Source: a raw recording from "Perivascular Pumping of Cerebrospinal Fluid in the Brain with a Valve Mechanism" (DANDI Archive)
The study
Penetrating branches of the middle cerebral artery were imaged by two-photon microscopy in living mice at two depths (0 and 100 µm), with air puffs to the whiskers used to study functional hyperemia, the blood-flow response to neural activity. The project asks how arterial wall motion could move cerebrospinal fluid along the spaces around these vessels.

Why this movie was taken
It is one of many such recordings, not chosen for what it shows, so it may be uneventful. Male C57BL/6JRj mouse 309, 104 days old, recording 10, cerebral cortex. Depth is 100 µm by session name, though the file's stock description says 0 µm. FITC dye in the blood makes vessel lumens bright, so their width reports diameter; walls and surrounding fluid are not labelled. One grayscale panel: the round profile near the centre is the penetrating artery in cross-section; other vessels lie around it. Baseline 0 to 30 s, air puffs 30 to 60 s (protocol timing), no stimulus 60 to 91 s. The 180 frames each average 30 raw frames (about 0.5 s), so heartbeat pulsation is not resolved. Contrast is fixed; motion and bleaching are uncorrected. No scale is recorded, and the picture may be rotated or mirrored.

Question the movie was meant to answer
Does the lumen of this artery change in width during or after whisker stimulation, and if so, when and by how much?

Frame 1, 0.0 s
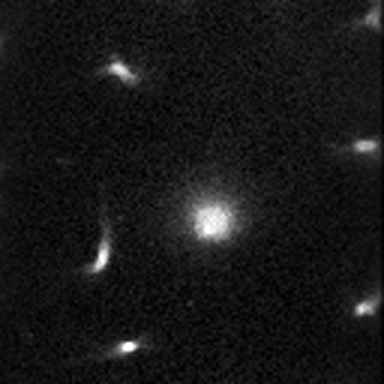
A penetrating arteriole carries blood from the cortical surface down into the whisker-responsive cortex, where it feeds the capillary bed. FITC in the plasma fills its lumen, seen here in cross-section as a compact, nearly round disc, as expected for a vessel diving steeply through the plane. The short, narrow segments around it are probably capillaries, which cross the thin optical section at various angles. The dark tissue next to the artery fits the capillary-poor zone known around cortical arterioles, and it also holds the unlabelled smooth muscle, perivascular space, astrocyte endfeet and neurons.

Smooth muscle tone normally sets the lumen's width. In other work, active neurons, interneurons and endothelium release or relay signals that relax this muscle, dilating arterioles within a second or two. Air puffs from 30 s will test whether that happens here; a widening wall could also push on the surrounding fluid.

At this moment the artery is at rest, before any stimulus, with an open, partly constricted lumen presumably held by resting tone, though one frame cannot show how tonic it is. The soft halo around it is probably out-of-focus dye, so the steep edge of the disc, not the halo, is the baseline for width.

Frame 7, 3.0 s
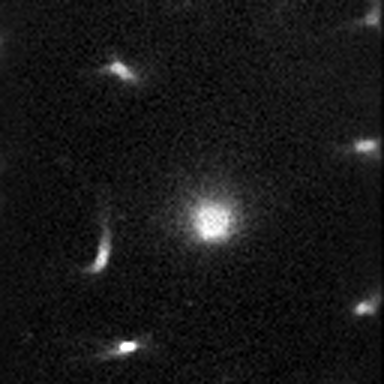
The arteriole widens slightly over these first three seconds. Its lumen starts about 3% below its baseline mean and ends about 2% above it, a rise of roughly 6% that moves steadily across successive frames rather than flickering. Smooth muscle may be relaxing a little as the recording begins, for example if the start of scanning rouses the animal. Settling of the focus is at least as likely, because the dyed plasma in the lumen dims a little over the same seconds. Several other recordings from this study open with a similar small rise, which points to something tied to the start of imaging. Spontaneous vasomotion is not ruled out either, since in other cortical arterioles it cycles over roughly ten seconds, longer than this stretch.

The surrounding capillaries keep their positions to within a small fraction of their width and stay filled with dyed plasma, so the tissue is steady enough for later changes in arterial width to be read. Slight brightness changes along the curved capillary beside the artery probably reflect passing red cells, which exclude the dye, or tiny shifts in focus, rather than a change in its calibre.

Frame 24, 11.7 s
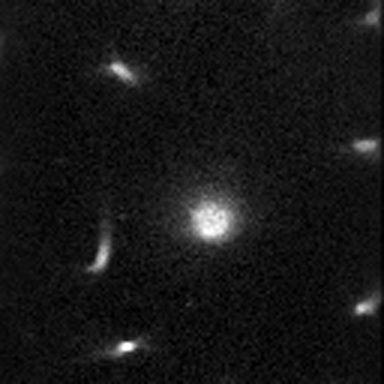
The arteriole stays near its resting calibre through almost twelve seconds of baseline, drifting by only a few percent. Its lumen is broadest at about 5 to 9 s, some 3% above the baseline mean, and has come back to within about 1% of the mean by 11.7 s. Smooth muscle tone may be waxing and waning slightly, as in low-amplitude vasomotion, but a slow settling of focus after the start of the recording could produce the same gentle rise and fall. The stretch is now about as long as one typical vasomotion cycle in other cortical arterioles, so a large spontaneous oscillation here is unlikely.

The capillaries keep their positions, and their brightness flickers by roughly a tenth from one half-second to the next. They do not brighten and dim together, which fits local variation in how many red cells displace dyed plasma in each segment better than a shared shift of the tissue through the focal plane. Any later dilation will have to exceed this baseline variability of a few percent in arterial width.

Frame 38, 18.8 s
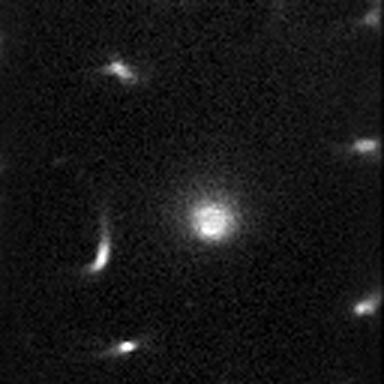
The arteriole still holds its resting calibre, with no sustained constriction or dilation over these seven seconds. Its lumen settles from about 1% above the baseline mean at 11.7 s to the mean by 18.8 s, a change no larger than the flicker between frames. Smooth muscle tension and blood pressure therefore remain balanced. Nearly nineteen seconds of baseline argue further against large, roughly ten-second vasomotion, though oscillations of a few percent remain possible.

The curved capillary beside the artery dims, brightens, fades and brightens again, by up to about a fifth, without clearly widening, while the other capillaries follow their own smaller fluctuations. Such independent behaviour fits variable red cell passage, which changes how much dyed plasma fills each segment from moment to moment. Small focal shifts could still affect differently angled capillaries unequally. Individual red cells are not resolved in these half-second averages.

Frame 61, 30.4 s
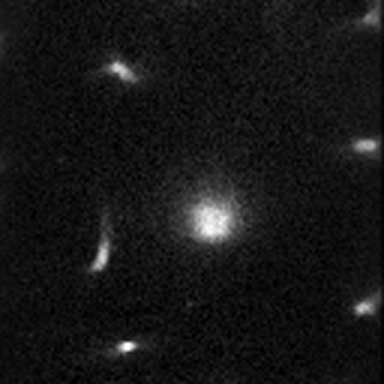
The arteriole reaches the start of whisker stimulation at its resting calibre. Through the rest of the baseline its lumen stays the same width within about 2%, and at 30.4 s it is no wider than before. By protocol timing the puffs began only about 0.4 s earlier, and this frame averages about half a second. In other work smooth muscle needs roughly half a second to two seconds to relax visibly, so an unchanged lumen here says nothing yet about whether the artery will respond. It does complete a stable reference, with no large spontaneous vasomotion over thirty seconds.

The curved capillary keeps flickering by about a tenth around an unchanged average, then loses about a third of its dye signal in the single half-second at 29.4 s and refills by 29.9 s. Its neighbours do not dim with it, so a passing cluster of red cells or a leukocyte displacing the plasma is more likely than a focal shift. Because this dip comes before the puffs, it is not a stimulus response.

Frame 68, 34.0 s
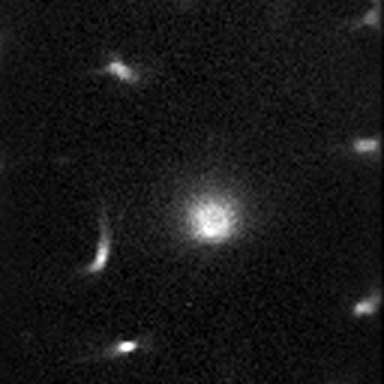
The arteriole begins to dilate between three and four seconds into whisker stimulation. Its lumen stays at resting calibre to about 32.9 s, is about 5% wider at 33.4 s and about 12% wider at 34.0 s, with the edge outward on all sides. Two successive outward steps, the second several times the baseline flicker of about 2%, make this a real widening. Because the centre of the artery stays in place and the dye in the lumen is no brighter, neither sideways motion nor a brighter plane explains it.

Smooth muscle is probably relaxing as vasodilator signals from active neurons, interneurons and endothelium lower its calcium, letting blood pressure stretch the wall. The delay is somewhat longer than the one to two seconds often seen elsewhere, but arterioles in other recordings from this study also start to widen two to three seconds after the nominal start of the puffs.

The curved capillary loses about half its dye signal at 32.9 s and has refilled by 34.0 s without changing width, more like a passing plug of blood cells than capillary constriction.

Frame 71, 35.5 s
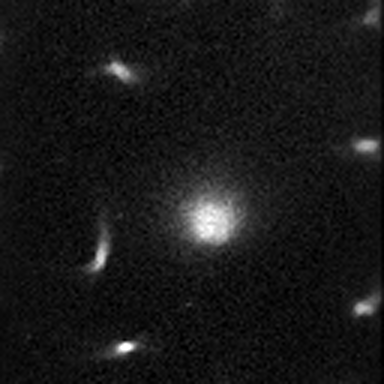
The arteriole dilates to a clear peak during the whisker puffs. Its lumen is about 15% wider than baseline at 34.5 s and about 17% wider at 35.0 s, then holds about 16% at 35.5 s, so the fast opening has taken roughly two seconds and is now complete or nearly so. In awake mice, penetrating arterioles likewise peak within the first five seconds of an air-puff train [PMC9780254], so the timing fits an ordinary response to the onset of stimulation.

Smooth muscle is probably being held relaxed by vasodilator signals from the active cortex, with blood pressure keeping the wall stretched. The outward wall movement encroaches on the perivascular space, whose fluid is unlabelled. The tissue seems to yield as well: several nearby capillaries, including the curved one and the brightest one, sit slightly farther from the artery than at baseline, by 2 to 3% of its resting diameter. Tissue displaced by arteriolar dilation has been measured directly in awake mice [PMC7441569].

The capillaries show no clear widening of their own. The arterial edge is a little softer than at baseline, so a small focus change may contribute, but not enough to account for the gain.

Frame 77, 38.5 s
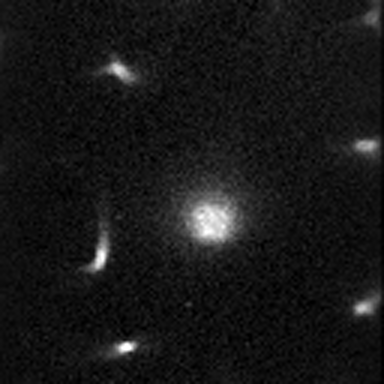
The arteriole passes its peak and begins to narrow although the puffs continue by protocol timing. Its lumen is still about 16% above baseline at 36.0 s, then falls frame by frame to about 13% at 36.5 s and 9% at 38.5 s. The inward movement is several times slower than the opening, at a little under 3% of the resting width per second.

Smooth muscle is probably regaining tone as the early vasodilator drive fades, drawing the wall inward against blood pressure. In awake mice, cortical neuron calcium peaks at the start of a whisker-puff train and declines while the puffs go on [PMC9780254], so adaptation of sensory drive is a plausible reason. The muscle's own response to stretch could add to it.

The capillaries on some sides of the artery remain slightly displaced outward, so the tissue has not yet followed the wall back. The curved capillary is somewhat fuller at 38.0 to 38.5 s, within its usual flicker and without widening, which red cell traffic could cause.

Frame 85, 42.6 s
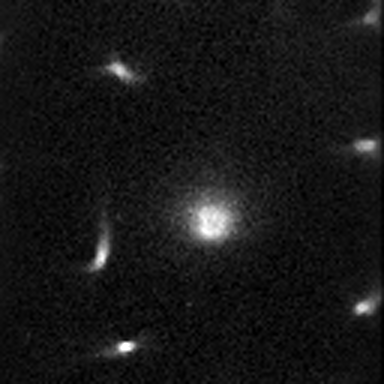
The arteriole returns all the way to its resting calibre while the whisker puffs continue. Its lumen is about 9% above baseline at 39.0 s, 6% at 40.0 s and 3% at 41.1 s, and lies at the baseline mean by 42.6 s. Each step is small, but together they form an unbroken decline over about seven seconds, so this is a real constriction back to rest rather than flicker.

The first response was therefore brief: smooth muscle relaxed in about two seconds and took several more to regain its tone. Fading vasodilator signals as cortical neurons adapt to repeated puffs are the likeliest reason. In other work on awake mice, dilation instead continues or grows during sustained puffs [PMC9780254], but when NMDA receptors were blocked it fell back after the initial peak, so the sustained component can be missing while the early one remains.

The capillaries stay filled with dyed plasma and keep their calibre. The curved one brightens at about 41 s and fades again by 42.6 s, as expected from passing red cells.

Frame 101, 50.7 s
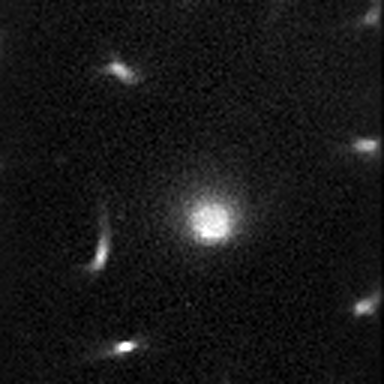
The arteriole rests at its baseline calibre through most of the next eight seconds of whisker stimulation, then starts to widen again. Its lumen averages within 1% of baseline from 42.6 to 50.2 s. At 50.7 s it is about 8% wider in a single half-second step, with the edge further out and dyed plasma filling the disc more evenly. A jump of that size is about four times the baseline flicker, so dilation is probably beginning, although it still rests on one frame.

Smooth muscle may be relaxing under renewed vasodilator drive, from a stronger burst of cortical activity, whisking or arousal. Two dilations about seventeen seconds apart, with a full return between them, could also reflect slow vasomotion, but none of this size appeared during the thirty seconds before the puffs. The long flat stretch rules out a strong, sustained hyperemic plateau here.

The capillaries show no clear widening. The curved one brightens at 49.2 s and dims again, probably from red cell traffic or slight focus change.

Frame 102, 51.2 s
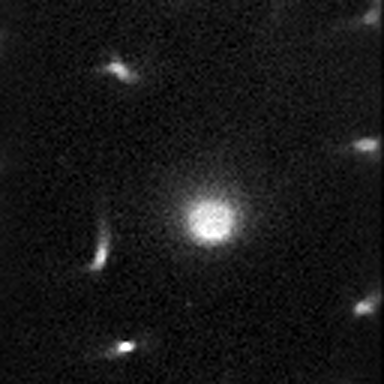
The arteriole is now dilating fast, about 21 seconds into the puff period. Its lumen goes from resting width at 50.2 s to about 8% wider at 50.7 s and about 19% wider at 51.2 s, with the edge further out on all sides. It has already passed the peak of the first dilation and is opening at close to 20% of its resting width per second.

Smooth muscle is probably relaxing quickly, so that blood pressure stretches the wall outward toward the unlabelled perivascular space. The late onset cannot be a simple response to the first puffs. Whisking bouts alone dilate cortical arterioles by about a tenth [PMC7758068], so a bout of whisking, movement or arousal could drive it; behaviour is not recorded here. In awake mice, 30 s of puffs also brings a late dilation that depends on astrocytes [PMC9780254], but that one builds up gradually rather than bursting from rest.

The capillaries show no matching widening, and their brightness stays within its usual flicker, so a focus shift would not easily explain such a large and even expansion.

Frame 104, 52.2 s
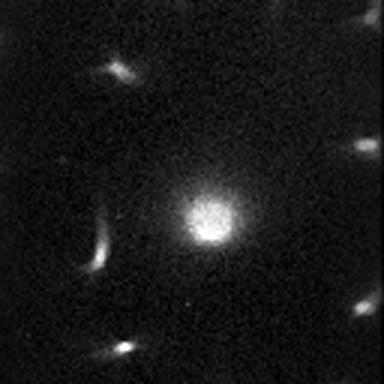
The arteriole reaches about a quarter above its resting calibre and stops opening quickly. Its lumen is about 24% wider than baseline at 51.7 s and about 25% wider at 52.2 s, so the fast phase has lasted roughly a second and a half. The dilation that began near 50.7 s is now beyond doubt, many times the baseline flicker. The smooth muscle is probably strongly relaxed, with the stretched wall now taking up more of the pressure load. If flow followed width alone, a vessel this much wider would offer less than half the resistance.

The surrounding tissue is displaced outward as the wall expands. The curved capillary, the brightest one and one on the opposite side of the artery have all moved away from it, in different directions, by roughly 3 to 5% of its resting diameter. A shared sideways shift would have moved them the same way, so local pressure from the widening artery on soft tissue is more likely, although a slight movement of the animal could add to it and would fit arousal as a driver.

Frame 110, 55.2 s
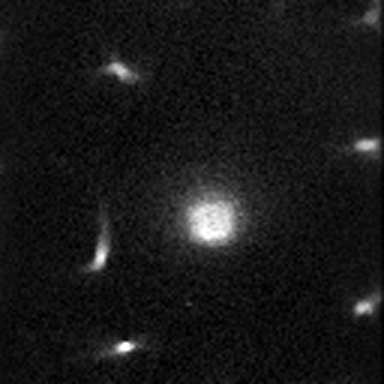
The arteriole holds its widest calibre for about two and a half seconds and then starts to narrow. Its lumen peaks at about 28% above baseline near 52.7 s, is still about 23% above at 54.7 s and has eased to about 20% by 55.2 s. The fast opening has thus given way to a short plateau in which pressure is balanced against the stretched wall, and the latest step probably marks muscle tone starting to return while the puffs continue by protocol timing.

This second dilation is larger than the first, which peaked at about 17%. In awake mice, dilation during 30 s of puffs also grows beyond its early peak, with smooth muscle calcium falling again 20 to 30 s in [PMC9780254], so a late component of the sensory response is possible. Arousal, whisking or vasomotion could do the same, and the full return to rest between the two events makes a single continuous response unlikely.

The capillaries hold their calibre and brightness, and several remain pushed slightly away from the artery, so the widening is not a change of focus alone.

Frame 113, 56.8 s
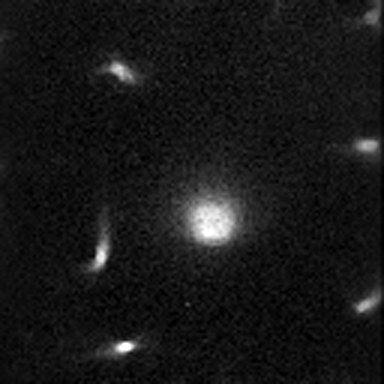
The arteriole is narrowing steadily from its widest calibre, while the puffs still continue by protocol timing. Its lumen falls from about 20% above baseline at 55.2 s to about 18% at 55.7 s and 14% at 56.8 s, so it is about halfway back to rest. The direction is the same across these frames and well beyond the flicker.

Smooth muscle is probably regaining tone as vasodilator drive fades, drawing the wall inward at roughly 4% of the resting width per second, several times more slowly than it opened near 51 s. A decline before the puffs end would fit a transient arousal or vasomotion event at least as well as sustained sensory drive.

One capillary at the far side of the artery brightens by about 40% at 55.7 s, then dims by 56.8 s and looks more drawn out. Its neighbours barely change, so a brief run of plasma with few red cells, followed by denser red cell traffic, is more likely than a shared focus shift.

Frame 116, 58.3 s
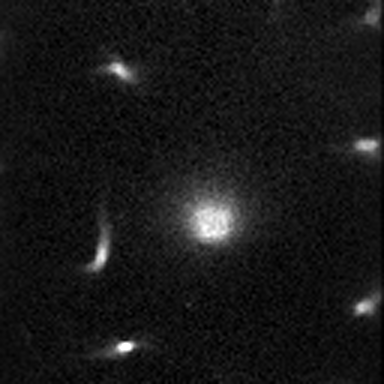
The arteriole keeps narrowing from its peak calibre, just before the puffs end by protocol timing. Its lumen is about 14% above baseline at 57.3 s, 11% at 57.8 s and just under 10% at 58.3 s, continuing the decline that began near 55 s. The lumen is also slightly softer-edged than at the peak, so a small focus change may contribute, but the steady course points to real constriction.

Smooth muscle is gradually regaining tone and drawing the wall inward against blood pressure. Because this begins several seconds before the puffs stop, loss of the stimulus cannot have triggered it; adaptation to the puffs, a fading arousal event or vasomotion remain possible.

The capillary on the artery's far side loses about a third of its dye signal at 57.3 s, then refills into a more compact shape by 57.8 s, while the curved one only flickers and shows no clear narrowing. A local cluster of blood cells passing through that segment is the likeliest reason.

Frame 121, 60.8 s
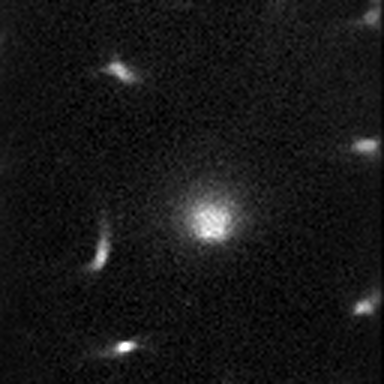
The arteriole passes the end of the puffs, 60 s by protocol timing, while still completing its return toward rest. Its lumen narrows from just under 10% above baseline at 58.3 s to about 6% at 59.3 s, 5% at 60.3 s and 2 to 3% at 60.8 s, with no break in slope when the stimulus stops. Smooth muscle is still slowly regaining tone. Less than a second after the puffs stop is probably too soon for their loss to show in the wall, so this narrowing is the tail of the decline that began near 55 s.

The dyed plasma inside the arterial lumen is also about 5% dimmer than before the dilation, with a softer edge, so a slight focus change could account for a small part of the apparent narrowing. The capillaries keep their calibre, and their brightness stays within its usual flicker, as expected if red cell traffic alone is varying there.

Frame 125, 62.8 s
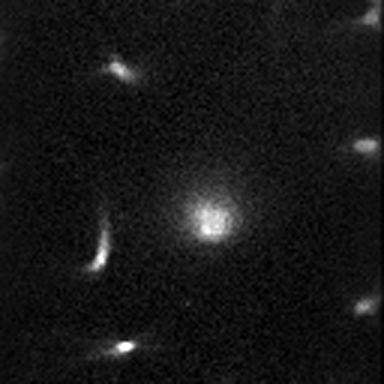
The arteriole completes its return to resting calibre, now nearly three seconds past the end of the puffs by protocol timing. Its lumen is within about 3% of baseline at 61.3 to 61.8 s and about 1% below it at 62.3 to 62.8 s, looking patchier along its upper margin. The whole descent from the peak has taken about eight seconds, and smooth muscle tone and blood pressure are again roughly balanced.

The end of the stimulus brings no renewed dilation here. In three of five other recordings from this study the artery widens again within about two to five seconds of the last puffs, and in awake mice the end of whisker puffs can prompt running [PMC9780254], so its absence suggests that this animal was not strongly roused when the puffs stopped.

The curved capillary becomes brighter and shows more of its length by 62.8 s without widening, while one capillary beyond the artery loses about 40% of its dye signal. These opposite changes fit local variation in red cell filling, though a slight tilt or focus shift could also contribute.

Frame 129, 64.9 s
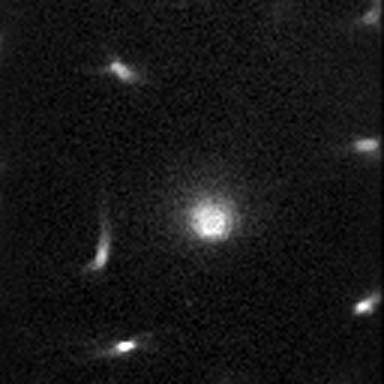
The arteriole holds its calibre almost five seconds after the puffs ended by protocol timing. Its lumen fills more evenly and its upper margin sharpens by 64.9 s, giving a rounder disc, but its width stays within the flicker and its centre barely moves. The patchy look at 62.8 s was therefore transient and does not mark a change in the wall. Smooth muscle tone and blood pressure still appear balanced, and there is no sign of a rapid constriction when the stimulus stops. Most of the narrowing from the late dilation came before the puffs ended, so this quiet stretch gives little support to sensory drive having held the artery open, though slow recovery could be hidden in the flicker.

One capillary beyond the artery fades at 63.4 s, then refills strongly by 64.4 s and stays bright, while the curved one dims and the others change little. Such a local change probably reflects fewer red cells displacing plasma there, although a small focus shift remains possible.

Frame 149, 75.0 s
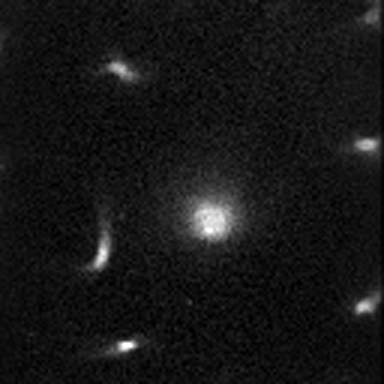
The arteriole stays near its resting calibre ten to fifteen seconds after the puffs ended by protocol timing. Its lumen holds within about 1% of baseline through about 72 s, then averages about 3% below it to 75.0 s, with its centre nearly unmoved. Smooth muscle may be regaining the last of its tone, or slightly more, but the change is close to the flicker. There is no post-stimulus dilation.

The clearer events are in two capillaries. The one on the artery's far side loses about two thirds of its dye signal at 67.4 s and has refilled by 67.9 s. At 69.4 s a dark gap then begins to split the curved capillary's plasma column into two bright parts; it persists for about two seconds, filling in by 71.5 s, and is gone at 72.0 s. Freely flowing red cells would blur together in a half-second average, so one or more cells, perhaps a leukocyte or a red cell cluster, probably slowed or briefly lodged there. Most capillary stalls recorded in mouse cortex last less than eight seconds [PMC10495839]. Neighbouring capillaries keep their shapes during the gap, making a focus shift less likely. The arteriole shows no matching change, so these interruptions appear local.

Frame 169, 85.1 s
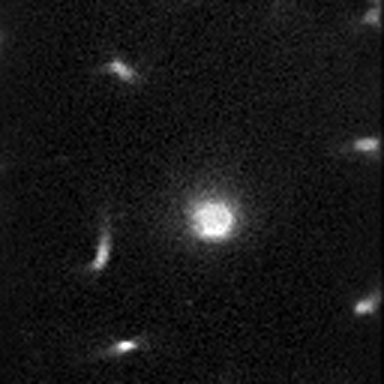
The arteriole dilates again about 25 seconds after the puffs ended by protocol timing. It keeps a steady calibre about 3% below its early baseline from 75.0 to 84.1 s. Its lumen then widens by about 5% at 84.6 s and about 10% at 85.1 s relative to that level, more evenly filled with dyed plasma and sharper-edged. The two steps follow each other in the same direction and exceed the flicker. The opening is as abrupt as the start of the one at 50.7 s, though it is so far smaller.

Smooth muscle has probably relaxed without whisker stimulation, through arousal, spontaneous whisking or movement, or vasomotion. That makes a spontaneous origin more plausible for the dilation at 51 s too, but bears less on the first one, which followed the start of the puffs.

The capillaries keep their calibre, and the curved one stays within its usual flicker. The artery's centre shifts very slightly as it widens and the dye in its lumen brightens a little, so a small movement of the tissue or focus could exaggerate the gain.

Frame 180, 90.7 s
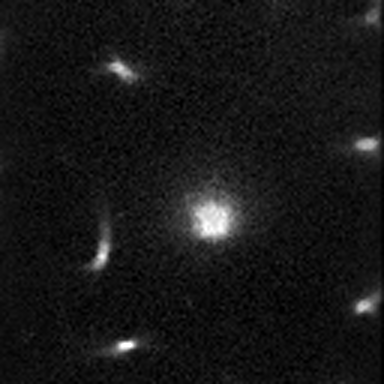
The arteriole stays dilated for about three seconds, then eases back toward resting calibre as the recording ends. Its lumen holds about 9% above baseline, or about 12% above the level just before, from 85.6 to 88.2 s. It is about 5% above baseline at 88.7 s and within 2% of it at 90.7 s. That persistence supports a real, brief relaxation of smooth muscle followed by returning tone, and here the closing takes only about two seconds. The capillaries keep their places and calibre. The lumen is slightly brighter and sharper than before, so a small focus change may account for part of the gain.

This dilation occurred without puffs, so arousal, whisking or vasomotion can widen this artery. It is less than half the size of the one near 51 s. Across the recording, the lumen widened three times above its baseline: by about 17% at 35 s, about 28% near 53 s and about 10% at 85 to 88 s. The first fits a response to the onset of the puffs, the second came late within them, and the third had no stimulus. One trial without behavioural records cannot settle the cause of each, but it shows no sustained hyperemic plateau.

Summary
A penetrating arteriole feeds whisker cortex, and its smooth muscle sets lumen width by balancing tone against blood pressure. In other work, active neurons and endothelium relax that muscle. Here FITC-filled plasma shows a lumen steady to within a few percent through the 30 s baseline, without large vasomotion. The artery began to dilate at about 33.4 s, peaked about 17% above baseline at 35.0 s and was back at rest by about 42.6 s, with the puffs still running by protocol timing. After eight quiet seconds it opened again from 50.7 s, peaked about 28% above baseline near 52.7 s, narrowed steadily from about 55 s and reached rest at about 61 s. The end of the puffs at 60 s brought no break in that decline and no new dilation. The lumen stayed at or slightly below baseline until 84.1 s, then widened to about 10% above it from 85 to 88 s without puffs and was nearly at rest at the end. Smooth muscle probably relaxed and regained tone each time. Capillaries did not clearly change calibre; some were pushed slightly away from the artery during the first two dilations. Small focus shifts may have altered apparent edges. Walls and surrounding fluid were not visible.

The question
Yes, the lumen changes width during stimulation, and again long after it. During the puffs it widened twice: by about 17% at 35.0 s, from 33.4 to about 42 s, and by about 28% near 52.7 s, from 50.7 to about 61 s. Both far exceed the baseline flicker of about 2%. After the puffs there was no immediate change, then a dilation of about 10% at 85 to 88 s. The first widening is probably a response to the start of the puffs: it peaks five seconds after their nominal onset, as in awake mice [PMC9780254], and arteries in five other recordings of this study, including one at the surface in this animal, widen at nearly the same moment by about 8 to 17%. Puff-induced arousal or movement could contribute. The cause of the second is open, since a late component of the response, arousal, whisking or vasomotion could all produce it, and the third shows that the artery can dilate without puffs. There was no sustained plateau.

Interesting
1. Two capillaries near the artery were briefly interrupted. The one on the far side lost about two thirds of its dye signal at 67.4 s and refilled by 67.9 s, and the curved one showed a dark gap from 69.4 to 71.5 s that was gone at 72.0 s. A leukocyte or red cell cluster may have briefly lodged there; most cortical stalls last under eight seconds [PMC10495839]. I am confident in the gap and unsure of its cause. Fast line scans with labelled leukocytes would test it.

2. In both dilations during the puffs the artery opened in about two seconds or less but took six to seven seconds to close. Relaxation may outpace the return of tone, moving the wall asymmetrically, which could matter for fluid transport. Confidence is fairly high for these two events, but the unstimulated one closed in about two seconds, so it may not be general. Fitted diameters from full-rate frames over many events would test it.

3. The curved capillary, the brightest one and one on the opposite side moved away from the artery as it dilated, by up to about 3 to 5% of its resting diameter near 53 s, and the first two moved largely back. Dilating arterioles displace soft brain tissue in awake mice [PMC7441569], so wall motion here may be shared between the perivascular fluid and the tissue. Confidence is moderate, since one capillary did not follow, slow drift is present and the last dilation showed no clear effect. Labelled tissue around the artery with motion correction would test it.

